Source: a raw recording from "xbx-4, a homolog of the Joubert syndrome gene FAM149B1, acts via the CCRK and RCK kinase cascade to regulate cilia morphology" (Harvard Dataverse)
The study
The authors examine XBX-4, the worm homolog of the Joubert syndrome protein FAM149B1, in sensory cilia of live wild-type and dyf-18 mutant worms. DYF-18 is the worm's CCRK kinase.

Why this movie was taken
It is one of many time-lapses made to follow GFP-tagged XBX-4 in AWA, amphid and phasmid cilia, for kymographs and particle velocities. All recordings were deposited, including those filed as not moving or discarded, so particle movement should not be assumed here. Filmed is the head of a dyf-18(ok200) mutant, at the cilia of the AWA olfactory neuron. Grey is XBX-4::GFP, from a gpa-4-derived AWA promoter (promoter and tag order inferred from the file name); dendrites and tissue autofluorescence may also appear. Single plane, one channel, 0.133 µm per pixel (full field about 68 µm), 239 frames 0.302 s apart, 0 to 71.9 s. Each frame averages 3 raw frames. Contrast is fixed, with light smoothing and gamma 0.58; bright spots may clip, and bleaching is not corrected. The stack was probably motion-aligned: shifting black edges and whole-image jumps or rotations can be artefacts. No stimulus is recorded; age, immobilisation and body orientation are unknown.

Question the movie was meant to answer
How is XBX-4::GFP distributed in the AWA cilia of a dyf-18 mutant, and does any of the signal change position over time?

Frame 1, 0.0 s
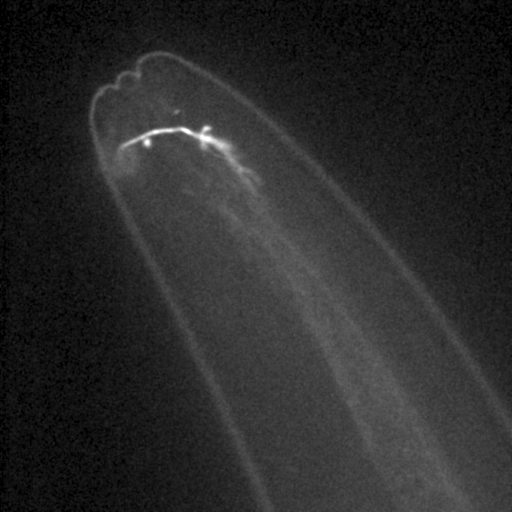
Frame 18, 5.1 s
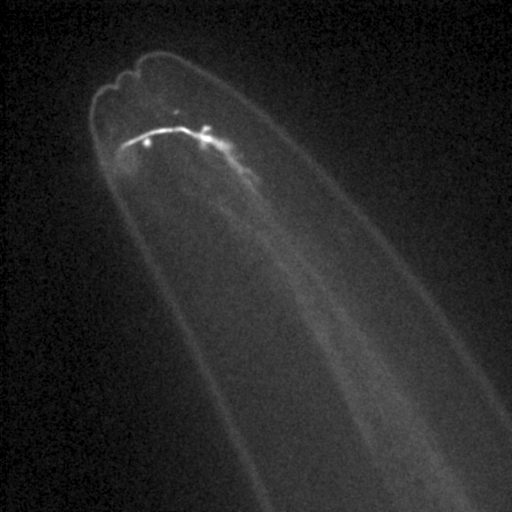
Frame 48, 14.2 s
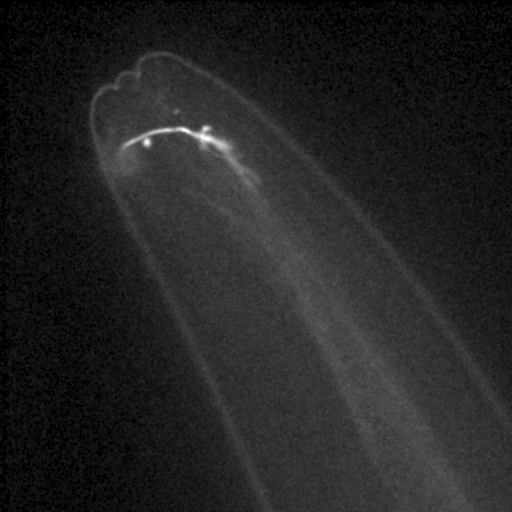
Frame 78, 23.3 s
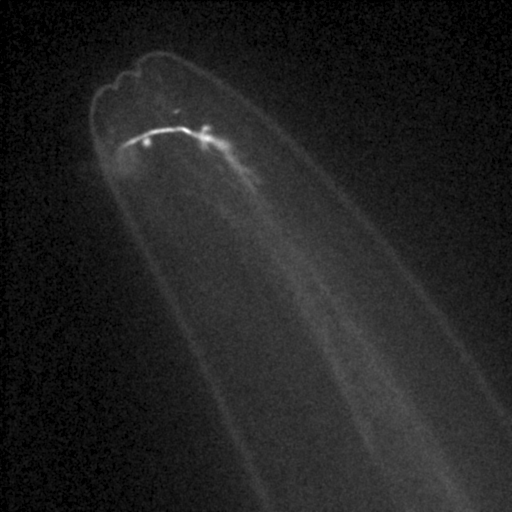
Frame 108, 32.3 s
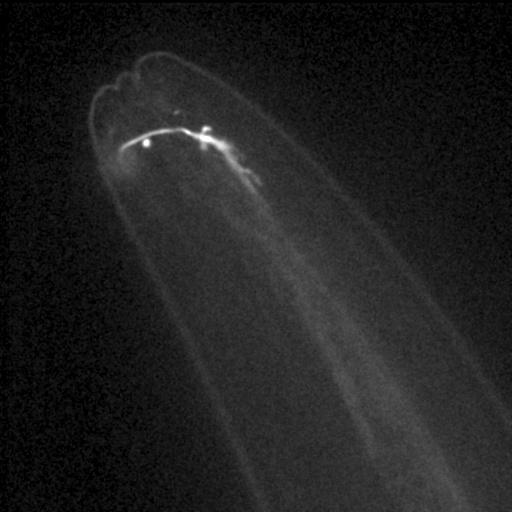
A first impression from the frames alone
Outward XBX-4 traffic has no visible return counterpart. Seen: strong patches run outward, but none of similar strength comes back, and no lasting build-up appears within the visible process. Known: dynein normally returns IFT components to the base. Inference: XBX-4 may leave trains at the tip and diffuse back, return in smaller trains that are too dim to see, or gather beyond the focal plane. The cases differ in what XBX-4 does, and a protein carried only outward would be unusual for a core train component. Return signals below about a tenth of the local signal would be missed.

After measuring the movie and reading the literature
Outward traffic dominates; a faint return is unproven
In this worm nerve-cell cilium the protein XBX-4 visibly travels outward and nothing nearly as strong comes back, but the movie cannot tell whether the return is merely faint, as is normal for this kind of transport, or partly missing.

Two things must be said first. The tests that would decide this, bleaching mid-cilium or an IFT-B marker in the same cell, cannot be run on these data. And my strictest test of a hidden return stream came out against calling it shown.

Cilia are served by intraflagellar transport (IFT): kinesin trains run out, dynein trains return. The reader saw XBX-4::GFP go out in a dyf-18 AWA cilium and nothing comparable return. That observation holds. In both focus segments of this cilium, patches leave the bright base and cross about 11 um at 0.6-0.7 um/s, the dendrite side is near floor, and the visible end does not brighten. Artificial return trains at 0.4 of outward contrast would have given more signal than was found, so an equally strong return is excluded for trains of that pattern. The outward pattern repeats in dyf-18_006 and 027, making 3 of 3 dyf-18 movies with clear polarity; 014 shows crossing tracks of uncertain polarity, and two wild types had no resolvable trains. Nothing can therefore be blamed on dyf-18.

Is there a faint return? After direction filtering, frames 99-239 have a peak near -0.9 um/s, about 0.27 of outward contrast if real. Uneven brightness along the line does not create it: an outward-only model gives 30 against 499. But when the residual is shuffled in blocks that keep local correlations, only 1 of 7 stretches remains significant (006 branch, p=0.005; main, p=0.060). Frames 1-96 fail in a check and peak at the mirror of the outward speed, the 027 peaks are slow or mere shoulders, and the distal half shows none. The block test is conservative and covariance is blind to faint returns, so the result is open rather than negative. The reliable limit is about 0.25 of outward contrast, not the reader's tenth.

Could processing have made the pattern? The raw kymographs show outward trains unfiltered, so frame averaging, smoothing and alignment did not create them. A single plane, 3-frame averaging and smoothing could hide small fast return trains, and alignment residue could add to the inward peak.

The ordinary account is favoured (about 60%). In C. elegans, IFT dynein trains carry 40-50 motors outward and 20-30 inward, inward ones more frequent, with equal flux; one Chlamydomonas train splits into about 2.4. Bright out, dim back is expected. The alternative, release at the tip and diffusion home as KAP does in Chlamydomonas, is about 20%. The deposit includes the authors' velocities, but the paper could not be opened, so what it says on return is unknown.

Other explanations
(a) XBX-4 leaves trains at the tip and mostly diffuses back, with little train-borne return: about 20%. For: return contrast at most about 0.27, no build-up. Against: contrast is not flux, and small trains would look the same. Precedent: KAP in Chlamydomonas goes out on trains and diffuses back. (b) Return by trains gathered or running out of focus: about 10%; single plane, distal half is dimmer and out of the plane is possible; not testable. (c) Return peak is noise or correlated residual (focus, wobble, alignment): about 35% for the peak itself, compatible with either (a) or the best explanation; the block null supports it, and one of four off-axis lines also exceeded its floor in-band (491 vs 292, against 499 vs 73 on the cilium). (d) A folded-back branch under the traced line: about 5%; dyf-18 AWA cilia do loop in other movies.

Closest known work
PMC5331336 (passages opened), nearest: C. elegans IFT dynein, Fourier-split kymographs, return trains smaller and more frequent, fluxes very similar, with a proportionally comparable decrease for kinesins and IFT-particle components. Same: bright out, dim back expected. Differs: XBX-1, not XBX-4; not AWA of dyf-18. Left as new: only that XBX-4 in dyf-18 AWA looks outward-dominated, possibly already in the source. PMC3112216 (passages opened): middle-segment speeds 0.75-0.79 out, -1.13 to -1.35 back. PMC5662288 (passages opened): Chlamydomonas; one outward train gives about 2.4 return trains; retrograde KAP rarely observed, it diffuses back. PMC11593760 (passages opened): AWA IFT; its AWA table title lists anterograde movement only. PMC9391949 and PMC13126320, passages opened: genetics and behaviour of XBX-4/DYF-18, no XBX-4 transport in those passages. PMC8500422 (search result only): mammalian CCRK and retrograde trafficking. PMC8692433: source, not openable.

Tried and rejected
My earlier reading, that directional filtering reveals a return stream, is withdrawn as a finding: a check's block null gave p = 0.060, 0.473, 0.134, 0.174, 0.005, 0.517 and 0.090 for main late, main early, 006 loop early and late, 006 branch, 027 distal and proximal. That null is conservative, since 11-px blocks carry any real return signal. Its column null gave 0.005, 0.264, 0.015, 0.045, 0.010, 0.642, 0.114. Lagged covariance did not find a return, but it missed spike-ins up to 0.4 and found only 0.7, so it cannot count against a faint one. Turnaround cross-correlation: inconsistent lags and equally large negatives. Unsegmented spectrum: contaminated by the refocus. 014 as two-way positive control: polarity unclear. Return tracks seeming to start near s=30-35 beside the bead: too few.

